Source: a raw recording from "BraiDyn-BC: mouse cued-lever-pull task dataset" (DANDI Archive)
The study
25 water-restricted, head-fixed mice were trained over 15 sessions to pull a lever with the right forelimb within 1 s of a tone and hold it for a water drop, while activity across the dorsal cortex and behaviour were recorded.

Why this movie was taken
It is one of many recordings collected to relate cortex-wide activity to movement and learning; this excerpt was not chosen for its content. Awake male VGluT1-Cre::Ai162 mouse, 185 days old, training day 8. GCaMP6s in excitatory neurons is imaged through the intact skull and reports population calcium, not single cells. Left panel: blue-excited fluorescence, fixed contrast. Right panel: blue minus violet dF/F (brighter = more active), relative to each pixel's 25th percentile in this clip, -4.2% (black) to +37.4% (white); some blood-flow signal remains on vessels. Olfactory bulbs top, visual cortex bottom, left hemisphere left. Clip 0 to 59.4 s, 199 frames about 0.3 s apart, each averaging 9 raw frames, so faster changes are blurred. Tones (0.2 s): 3.8 s (pull too short), 23.4 and 43.7 s (successful); water at 23.7 and 44.1 s. Longer pulling bouts: 4.0-5.4, 13.2-15.1, 23.5-26.6, 43.9-47.3, 49.5-51.2 s; shorter uncued bouts and licks also occur. Spatial scale not recorded.

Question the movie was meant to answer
Does cortical activity change around tones, pulls, licks and water, and if so where and when?

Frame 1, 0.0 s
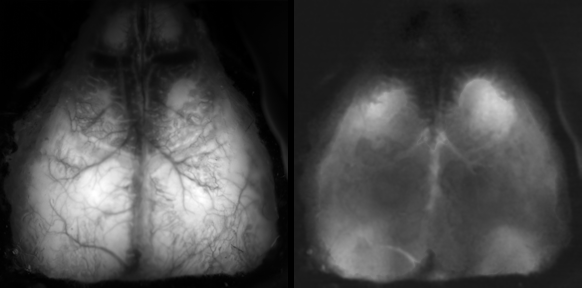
The dorsal cortex of an awake mouse is already active almost 4 s before the first tone, in a regional pattern rather than uniformly. Excitatory neurons here carry GCaMP6s, which brightens when spiking and synaptic input raise their calcium; each patch pools many cells and their processes, weighted toward the superficial layers, and the indicator's slow decay outlasts the spikes. From front to back, the exposed tissue includes olfactory bulbs, frontal motor areas, somatosensory cortex and visual cortex, with the midline sinus and its tributaries draining both hemispheres.

In other mouse work, movement is accompanied by activity across the whole dorsal cortex (PMC8324299), and frontal motor areas help plan and drive licking and forelimb movement. The tone, right-forelimb pull and water should therefore test auditory, motor, forelimb and orofacial circuits, with crossed control predicting a left-hemisphere bias for the forelimb.

Now, both anterolateral frontal areas stand about 20% above their own low-activity baselines, the right slightly more, and posterior, probably visual, cortex is moderately raised on both sides. The central somatosensory-parietal territory stays quieter. A short uncued pull (0.0-0.5 s) and licks (0.0-0.2 s) are recorded just as the clip opens, so movement probably drives this; one frame cannot separate limb, tongue and arousal. The bright midline and branching lines follow vessels, so they probably reflect residual blood signal rather than neurons.

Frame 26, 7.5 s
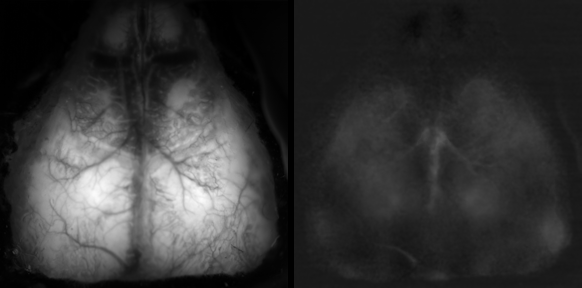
The cortex is recruited broadly by two movements, each starting with a burst in posterior, probably visual, cortex and ending in central cortex. As the opening pull and licks finish, left posterior cortex peaks at 0.3 s (about 29%, right 19%), then by 1.2 s little remains but a left-biased central focus and active olfactory bulbs. Most cortex is below baseline at 1.8-2.4 s; a weak frontal rise, right-biased laterally, passes at 3.0-3.3 s with no recorded pull or lick.

The first tone (3.8 s) is followed by a pull at 4.0 s. Excitatory populations in both hemispheres rise by 4.2 s, and posterior cortex bursts nearly symmetrically at 4.5 s (about 26%), along with frontal areas. By 5.1 s paired medial somatosensory-parietal areas dominate, probably including limb and trunk cortex. Bilateral recruitment suggests whole-body movement, sensory feedback and arousal beyond right-forelimb control; tone and pull are too close together to separate. The bulbs rise again, perhaps with sniffing, but their earlier rise shows that the tone is not required.

By 6.3 s frontal cortex is below baseline while the central patches fade more slowly, through lingering activity or indicator decay, and by 7.2 s most cortex is quiet. At 7.5 s a weak, broad rise begins as another short pull starts, with brief signal along the sinus that is probably vascular.

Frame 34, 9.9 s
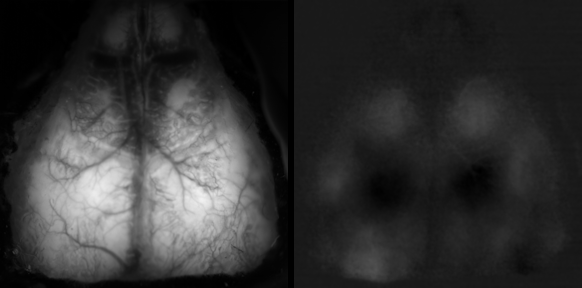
A short uncued pull (7.5-8.1 s, no licks recorded) accompanies another cycle: broad central recruitment, quiet, then renewed frontal activity. At 7.8 s excitatory populations rise across somatosensory-parietal cortex on both sides, to only about 9%, with frontal areas near 4%. By 8.4 s a left central focus, possibly forelimb or trunk cortex, stands out, and both posterolateral margins, probably visual, are raised. The central emphasis fits limb feedback, and the weak frontal and lateral response fits the absence of licking, although the small left bias leaves most of the activity bilateral.

Most of the signal is lost between 8.4 and 9.0 s. That is fast for GCaMP6s, so imperfect blood-signal correction may contribute. From 9.6 s frontal areas rise bilaterally while paired medial somatosensory-parietal areas sit below baseline. By 9.9 s lateral cortex and a left posterior patch have joined. This resembles the opening pattern, suggesting a recurring internal or behavioural state, perhaps orofacial movement or preparation, in which central activity is withdrawn.

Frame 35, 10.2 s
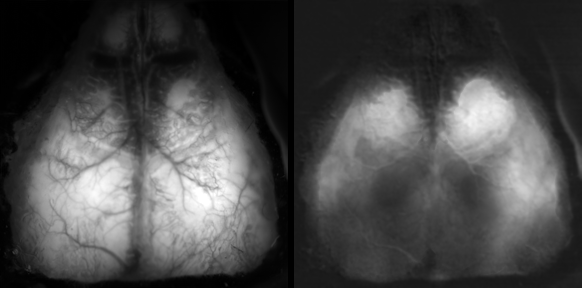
Excitatory populations in both frontal motor areas fire into a strong, nearly synchronous burst as the mouse makes a short uncued pull (10.1-10.5 s) with a lick at 10.3 s, turning the weak rise at 9.9 s into a large one (about 25-30%) within about 0.3 s. Lateral cortex joins on both sides, more strongly on the right, along a band that probably includes face and whisker somatosensory areas. Frontal motor cortex and this lateral band are a plausible pair for licking, one driving it and the other receiving touch and muscle feedback; pull and lick fall within the same frame, so their shares cannot be separated. No tone occurs here, so sound is not needed, and the right-sided bias argues against a right-forelimb command as the main source.

The medial somatosensory-parietal areas have climbed out of their dip to modestly above baseline, so they are lagging rather than still suppressed. The left posterior patch no longer stands out. The sharp frontal borders partly follow vessels and the clearer skull, so they need not mark functional boundaries.

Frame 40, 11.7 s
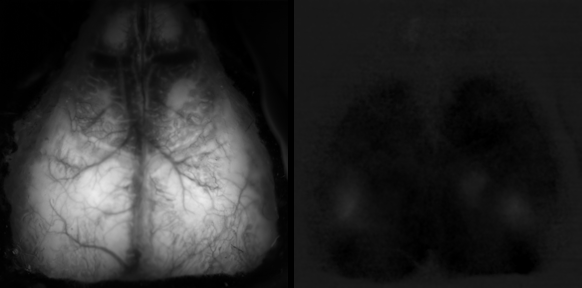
The frontal burst ends with the short pull and lick, and most of the cortex goes quiet, leaving only small sensory foci. Excitatory populations in both frontal motor areas lose most of their signal by 11.1 s and fall below baseline by 11.7 s. The lateral band fades alongside them, more slowly on the right. A fall over about a second fits drive stopping abruptly while GCaMP6s calcium decays. The later dip, also strong at the posterolateral margins in probable visual cortex, could reflect reduced firing or under-corrected inflow of light-absorbing blood after the burst.

The decline is not uniform. A right posterolateral focus, perhaps whisker cortex, stands out by 11.1 s, a more medial right patch, perhaps limb or trunk cortex, is distinct by 11.4 s, and a weak left posterolateral focus appears at 11.7 s as its right counterpart dims. Whisking or postural feedback could keep these areas active after motor drive ends. The olfactory bulbs rise weakly from 10.8 to 11.4 s, perhaps with sniffing. No pull or lick is recorded after 10.5 s, so these late foci reflect aftereffects of that movement or movements the sensors missed.

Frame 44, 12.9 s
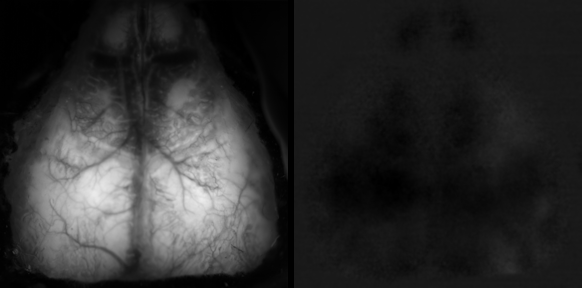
Weak activity moves into right posterior, probably visual, cortex, then subsides as central cortex goes quiet. The posterolateral and medial foci seen at 11.7 s fade by 12.0 s, while excitatory populations farther back on the right, lately among the most depressed, rise above baseline. They peak around 12.3-12.6 s and have mostly declined by 12.9 s. The left shows only a faint counterpart. A spontaneous wave spreading back from the posterolateral focus, or visual input after an eye movement, could explain this; frames 0.3 s apart cannot separate spread from sequential activation.

Frontal cortex returns close to baseline by 12.3 s, so its dip was brief. Medial frontal and central somatosensory areas then fall below baseline by 12.9 s, most deeply on the left, while right anterolateral cortex is slightly raised. This partly resembles the central withdrawal at 9.6 s. It comes just before the uncued pull at 13.2 s, so it could be a preparatory state, but one instance cannot show that, and no left forelimb-area rise precedes the pull here.

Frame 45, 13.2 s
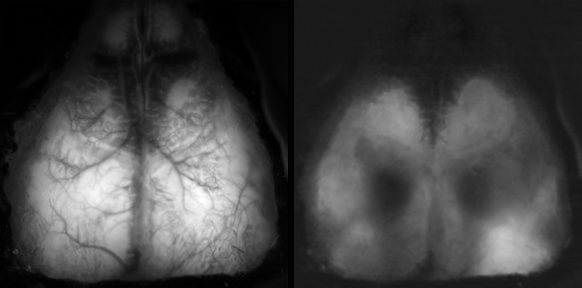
Excitatory populations across most of both hemispheres fire almost together as the uncued pull begins, lifting cortex from near or below baseline within one frame step. No tone precedes it, so sound is not needed for this broad recruitment. Right posterior, probably visual, cortex rises most, where the weak patch appeared at 12.3-12.6 s; that patch may have been an early stage of this event. The left counterpart is much weaker, so arousal alone does not explain the asymmetry.

Frontal motor areas rise on both sides, now more on the left, reversing the 10.2 s bias. With left lateral, perhaps face or whisker, cortex also raised, this fits crossed right-forelimb drive plus orofacial movement. The paired medial somatosensory-parietal areas recover only to about baseline, unlike their strong activity during the first pull at 5.1 s. Limb feedback may arrive later. Pull onset falls about within this frame's averaging, so command and feedback cannot be ordered.

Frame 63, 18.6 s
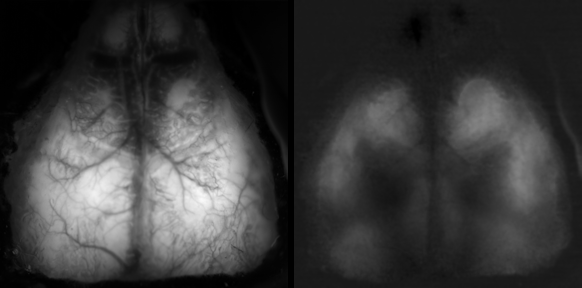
Excitatory activity during the uncued pull moves from a right posterior burst with frontal and lateral cortex to central cortex, shuts down after release, then returns in the frontal-lateral state. At 13.5 s right posterior, probably visual, cortex passes the display ceiling (over 37%), while left posterior cortex is much weaker. At 14.1 s nearly all cortex is active, with left posterolateral and lateral, probably whisker or face, cortex and left medial frontal cortex strong. That left bias fits crossed forelimb drive, though licks at 14.0-14.4 s mean the mouth and face contribute. By 15.0 s, as the pull ends, the paired medial somatosensory-parietal areas dominate, with arms reaching posterolaterally. This repeats the late-pull pattern at 5.1 s and supports delayed limb or postural feedback; the load sensor records the clip's largest body movement at 14-16 s, which helps explain why both hemispheres are engaged.

Frontal cortex drops below baseline by 16.2 s while central areas and olfactory bulbs stay raised; by 16.8 s almost everything is quiet. Frontal areas rise weakly at 17.1-17.7 s, with no recorded pull or lick and little body movement, dip, and rise again with the lateral bands by 18.6 s, right-biased, with central cortex low and the bulbs below baseline. The first rise needs no recorded movement, so preparation or internal state is plausible; the second leads into a short pull.

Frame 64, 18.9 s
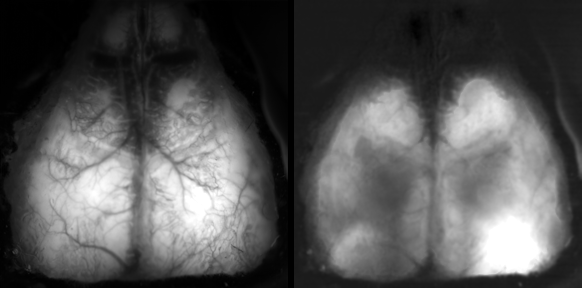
Excitatory populations in right posterior, probably visual, cortex fire in a massive synchronous burst as a short uncued pull begins (18.8-19.4 s), going from weakly raised to beyond the display ceiling (over 37%) in one frame step, so the true peak is hidden. Blue-excited fluorescence also brightens there, so violet subtraction alone does not create the event. The rest of the cortex rises with it: frontal areas strengthen on both sides, lateral bands brighten, and central somatosensory cortex lifts but stays lowest. The left posterior counterpart rises far less.

This is the site that burst at 13.2-13.5 s, also at pull onset, so the burst probably accompanies movement onset; no tone is required. Arousal, limb and orofacial drive (licks at 19.1-19.3 s) could explain the widespread part; the one-sided focus needs something more, such as an eye movement, input to the left eye or a locally excitable patch. Some GCaMP6 mouse lines show interictal-like cortical events, but those are typically symmetric, favour anterolateral cortex and are usually small or absent in visual cortex (PMC5604087), which makes that reading less likely; calcium alone cannot exclude it. Spread from the focus and simultaneous recruitment cannot be separated.

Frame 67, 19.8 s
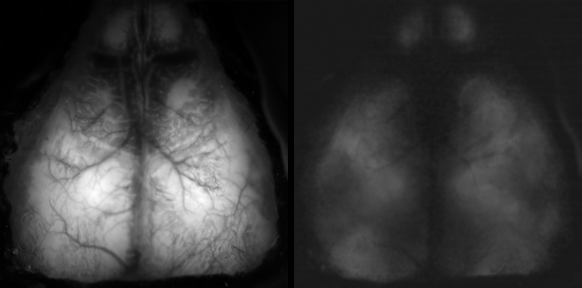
The synchronous burst fades quickly, and what survives the short pull is central somatosensory-parietal activity. Right posterior cortex falls from beyond the display ceiling to moderately raised by 19.2 s and only weakly raised by 19.8 s, no longer above its left counterpart. This was therefore one brief event, not a sustained discharge. The first drop is surprisingly fast for GCaMP6s, so blood or other correction errors may exaggerate it.

Frontal areas fade on both sides, reaching near baseline medially. Central excitatory populations instead hold or rise slightly through 19.5 s while their surroundings fall, so paired medial patches stand out, the right one trailing posterolaterally. They then dim too. The olfactory bulbs climb from below baseline through 19.8 s, perhaps with sniffing. The same turnover to central cortex followed the earlier pulls. Here the pull lasts only until 19.4 s, with licks at 19.1-19.3 s, so a brief movement is enough, and limb or postural feedback remains a plausible source.

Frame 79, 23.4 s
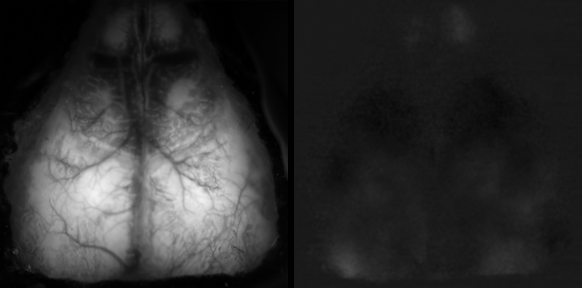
After the burst, the cortex passes through a deep quiet phase and one more frontal-lateral cycle, so it is near baseline when the tone arrives. The signal falls below baseline first in medial frontal cortex and along the midline by 20.1 s, then almost everywhere by 20.4-21.0 s. Reduced firing or an under-corrected blood response to the burst could explain this.

By 21.3-21.6 s, excitatory populations rise again in both frontal areas and both posterior, probably visual, areas, with the bulbs depressed. At 21.9 s frontal activity jumps to about 17-20% and extends into the lateral bands, while central cortex stays low; it has more than halved by 22.2 s, when the weak posterior activity is left-biased. No pull or lick is recorded here and the load sensor shows little movement before it, so a strong frontal-lateral event does not require a registered movement. Whisking, an attempted lick or preparation could drive it.

By 22.8 s the pattern has collapsed into weak central activity on both sides, with a right posterolateral focus and a small left posterior one. At 23.4 s frontal cortex is slightly below baseline, with no clear tone response or left forelimb-area rise yet; the tone is only just starting.

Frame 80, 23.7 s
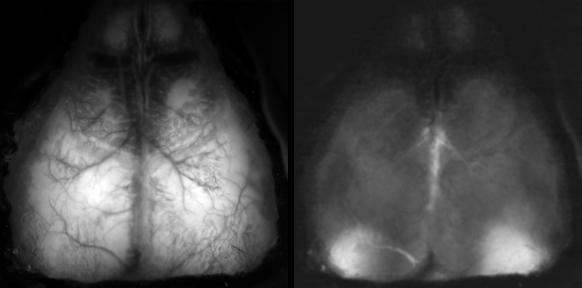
Excitatory populations in posterior, probably visual, cortex burst on both sides as the cued pull begins (23.5 s), going from faint to about 24% (over 30% at their cores) in one frame step. A weak left posterior patch was already present at 23.4 s, so the tone or pull may have amplified an event already underway; their onsets are too close to separate. Neither focus lies in expected auditory or forelimb cortex. Similar bursts opened the uncued pulls at 13.2 and 18.8 s, so the tone is not needed, and movement onset, with arousal or an eye movement, is the more likely common factor. The near-symmetry here argues against a fixed right-sided patch as the only source.

Frontal, lateral and central cortex rise only modestly and bilaterally, with no distinct left forelimb focus, so crossed motor drive is not evident. The midline sinus and a left posterior vein also brighten, so blood or brain-movement errors may contribute to the broad rise. Water is only now arriving and licks are not recorded until 23.9 s, so a reward response cannot yet be judged.

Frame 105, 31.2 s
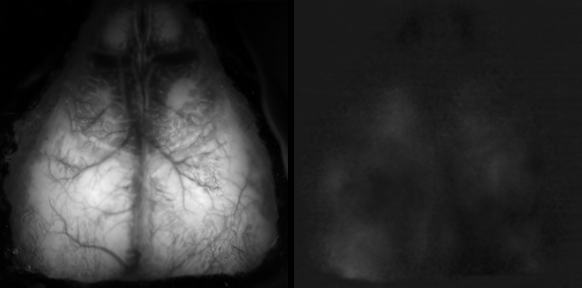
Excitatory populations sustain frontal and central activity together during the rewarded pull, after the posterior burst has gone. Frontal areas, lateral bands and paired medial somatosensory-parietal areas peak at 24.0-24.6 s, with the olfactory bulbs rising behind them, and then hold a lower plateau to 26.7 s. Around the earlier uncued pull, frontal activity gave way to central. Here licks are recorded from 23.9 to 26.7 s, so licking and swallowing probably keep orofacial circuits engaged alongside limb and postural feedback; movement, reward and arousal cannot be separated. The near-symmetry again argues against right-forelimb drive alone.

About a second after release, by 27.6-27.9 s, most cortex is at or below baseline, deepest at the two posterior burst sites, perhaps through reduced firing or residual blood signal. Midline, probably retrosplenial and medial frontal, and posterior cortex rise at 28.2-28.5 s, just before a short uncued pull with licks (28.7-28.9 s). Broad activity follows, then medial central patches and bulbs at 29.1-30.0 s. Even a very short movement can therefore be followed by the sequence, though weakly. By 31.2 s only faint patches remain.

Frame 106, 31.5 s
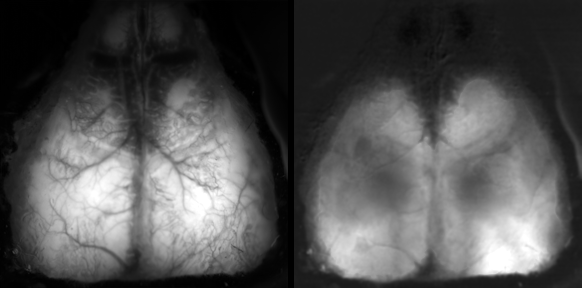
Excitatory populations across nearly the whole dorsal cortex fire in a synchronous burst as an uncued pull begins (31.5-32.6 s), strongest in right posterior, probably visual, cortex, which goes from about baseline to beyond the display ceiling in one frame step. Blue-excited fluorescence rises there too, so violet subtraction alone does not create it. The left counterpart is strongly raised but smaller. At 31.2 s the only clear posterior patch was on the left, so a faint patch does not reliably mark where the next burst will be largest.

Frontal areas and lateral bands rise on both sides, while paired central somatosensory areas rise least and the olfactory bulbs sit below baseline. This closely repeats 18.9 s, again at the onset of an uncued pull and before most of its licking (from 31.7 s). The repeat strengthens the link between posterior bursts and movement onset and makes a right-biased contribution, such as an eye movement, left-eye input or a more excitable patch, plausible. An arousal shift or interictal-like discharge remains possible; calcium alone cannot choose.

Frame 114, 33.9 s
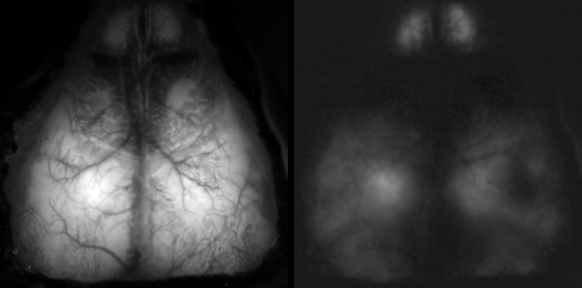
Excitatory populations hold the burst for a second frame, then hand activity over to central cortex and the olfactory bulbs as the uncued pull and licks continue to 32.6 s. At 31.8 s the right posterior focus still reaches the display ceiling, while the lagging paired central areas have nearly caught up with frontal and lateral cortex. Central recruitment therefore trails the burst, and this event lasts longer than the one at 18.9 s, as does the pull.

By 32.4 s most of the posterior signal is gone, and medial somatosensory-parietal areas, probably limb and trunk cortex, stand out on both sides. A smaller second rise at 33.0 s, after release, favours left posterior cortex, so successive events can switch sides. Frontal areas then fall to about baseline by 33.9 s, leaving a compact left central focus, strongest at 33.3-33.6 s, and a broader, weaker right patch. The left bias could reflect right-limb feedback as the forelimb returns, and the load sensor shows raised body movement at 32-34 s. The bulbs brighten strongly through 33.6 s, perhaps with sniffing. The frontal-to-central sequence thus again accompanies movement without a tone.

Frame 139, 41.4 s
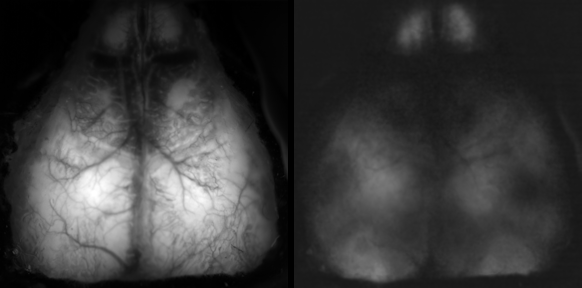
Excitatory populations keep alternating between frontal-lateral and central activity, and each cycle follows a short uncued pull with licks (34.7-35.2, 37.5-37.8 and 39.9-40.3 s). At 35.1 s frontal and lateral cortex rejoin the still-active central patches; by 36.3 s frontal areas are below baseline and only weak medial patches with posterolateral arms remain. At 37.5 s, as the second pull starts, right posterior, probably visual, cortex bursts from below baseline to about 31%, its activity extending forward along the lateral margin, with a smaller left focus and both frontal areas raised; it holds through 37.8 s. This right-biased burst at the onset of an uncued pull, after those at 13.5, 18.9 and 31.5 s, favours a source tied to movement onset with a right-sided bias, perhaps including eye movement.

By 39.0 s nearly all cortex is below baseline, including the burst site. The sinus and a left posterior vein brighten briefly at 40.2 s with the third pull, then fade while cortex keeps rising to 40.8 s, so the cortical response is probably mainly neuronal even if a fast vascular or motion error adds to its start. By 41.4 s central and posterior areas persist as frontal activity fades. The bulbs peak at 41.1 s, after frontal and central cortex, perhaps with sniffing.

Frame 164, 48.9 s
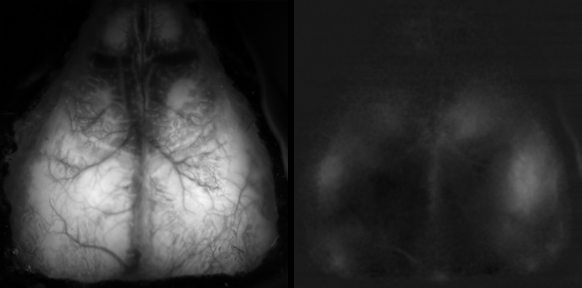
Excitatory populations repeat the rewarded-pull state: frontal, lateral and central cortex stay active together through the hold, then shut down after release. After a quiet phase at 42.0-42.3 s, frontal areas and lateral bands rise weakly on both sides from 42.6 s, joined from 42.9 s by strips beside the midline, probably retrosplenial cortex. This begins about a second before the 43.7 s tone, so the tone does not cause it; preparation or waiting is possible.

After pull onset (43.9 s), frontal, lateral, central and posterior cortex rise together to a peak at 44.4-44.7 s, with the sinus brightening at the start and the bulbs following. Posterior activity is small and largely gone by 45.6 s, while frontal and central activity dips and rises again at 46.2 s, centrally right-biased, which again argues against right-forelimb drive alone. Licks run from 44.2 to 47.5 s, so two rewarded holds now pair prolonged frontal activity with prolonged licking and probably swallowing, added to limb feedback.

By 48.9 s central cortex is at or below baseline, but lateral foci, probably whisker or face cortex, remain, much stronger on the right. Whisking or facial movement before the 49.5 s pull could drive them. The lingering midline signal probably reflects blood in the sinus.

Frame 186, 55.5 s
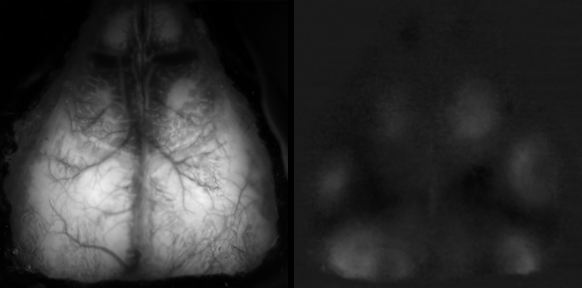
Excitatory populations again pass from broad to central activity during an uncued pull, then burst posteriorly after release and later return to a frontal-lateral state. At 49.8-50.1 s frontal, lateral, central and posterior areas are raised on both sides. The sinus and a left posterior vein are brighter still, so blood or brain-movement errors may inflate this rise. By 51.0 s, near release, paired medial somatosensory-parietal areas dominate, the left more strongly, with the bulbs. The left bias fits right-limb feedback. Licks stop at 50.4 s although the pull lasts to 51.2 s, and frontal activity falls by about two thirds between 50.4 and 51.0 s. This supports, but does not prove, that licking and swallowing, rather than holding, prolonged it in the rewarded holds.

Just after release, at 51.6 s, posterior, probably visual, cortex peaks at about 20% on both sides, slightly right-biased, with central cortex and bulbs raised; by 52.2 s it is still active while frontal and lateral cortex lie near or below baseline, so posterior activity does not require the frontal state or a pull onset. A weaker broad rise at 53.4 s accompanies a very short pull and licks (53.1-53.3 s) and largely subsides by 54.3 s. By 55.5 s right-biased frontal areas, both lateral foci and left-biased posterior cortex are active while parts of central cortex are depressed. This partly resembles the opening state, with no pull or lick recorded at that moment.

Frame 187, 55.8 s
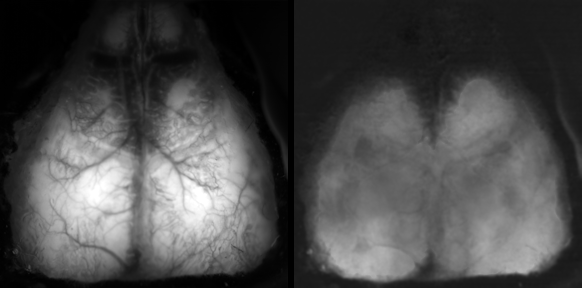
Excitatory populations across both hemispheres fire in a near-synchronous burst as a short uncued pull with licks begins (55.8-56.1 s), lifting almost the whole dorsal cortex from a patchy frontal-lateral state within one frame step. Probable visual cortex rises most on both sides, nearly equally, followed by both frontal areas. Central somatosensory-parietal cortex climbs out of its dip to about the same level as lateral cortex, a more even recruitment than in the earlier bursts. The olfactory bulbs stay out, and the midline sinus is slightly dimmer than the surrounding cortex, so a blood artefact is unlikely to be the main source. Blue-excited fluorescence also brightens.

No tone occurs, so this again points to movement onset and the arousal that accompanies it; an interictal-like discharge cannot be excluded. The burst is broader and more symmetric than those at 18.9 and 31.5 s and stays below the display ceiling. A right-sided source is therefore not needed for every burst; shared thalamic or neuromodulatory drive could recruit both hemispheres. Spread within 0.3 s cannot be resolved.

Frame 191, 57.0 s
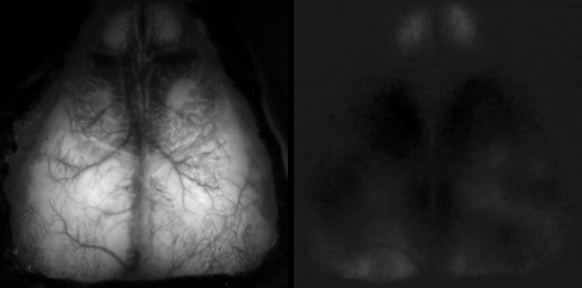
Excitatory populations hold the burst for one more frame, then pass activity to central cortex and the olfactory bulbs before most of the cortex shut down, all within about a second of the short pull and licks ending (56.1 s). At 56.1 s the lagging central somatosensory-parietal areas catch up, especially on the right, while posterior cortex already weakens slightly. By 56.4 s medial frontal cortex has dropped fastest, so paired central patches, probably limb and trunk cortex, stand out. The right patch outlasts the left, with an arm reaching posterolaterally at 56.7 s. By 57.0 s both frontal areas are below baseline, more deeply on the left, and only weak left posterior activity and faint right central activity remain.

The bulbs start rising at 56.1 s and stay raised as frontal cortex falls, perhaps with sniffing. This repeats the sequence after the 18.9 and 31.5 s bursts, which also began with uncued pulls, so limb or postural feedback after movement, or a shared movement programme, remains plausible. The rapid fall and frontal undershoot may be exaggerated by imperfect blood correction.

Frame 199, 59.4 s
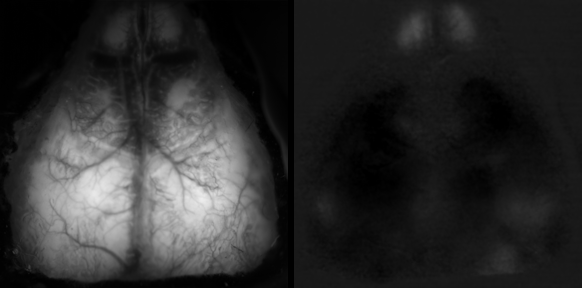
Excitatory populations drop into a deep quiet phase, then run one more frontal-lateral burst that hands over to central cortex and fades. At 57.3-57.6 s nearly the whole cortex is below baseline, first and deepest in both frontal areas, through reduced firing or under-corrected blood signal. By 57.9 s, with a short uncued pull (57.8-58.1 s) and licks (57.9-58.1 s), those areas and the lateral bands are strongly active, more on the right, while posterior cortex stays at or below baseline. This separates the frontal-lateral state from the posterior-led bursts and repeats the pull-and-lick event at 10.2 s, so licking is a likely driver.

Central somatosensory-parietal cortex begins to join by 58.2 s and peaks, weakly, at 58.5 s as frontal activity declines. By 59.1 s a right posterolateral focus, perhaps whisker cortex, outlasts the rest, as after 10.2 s; at 59.4 s it is weaker, beside a faint right posterior patch. The bulbs brighten as frontal cortex falls, perhaps with sniffing.

No tone occurs here. Across this minute, every recorded pull, cued or not, is followed by a rise across much of the cortex, so activity is clearly tied to movement; which part belongs to limb, tongue, posture or arousal, and whether the tone adds anything, remains unresolved.

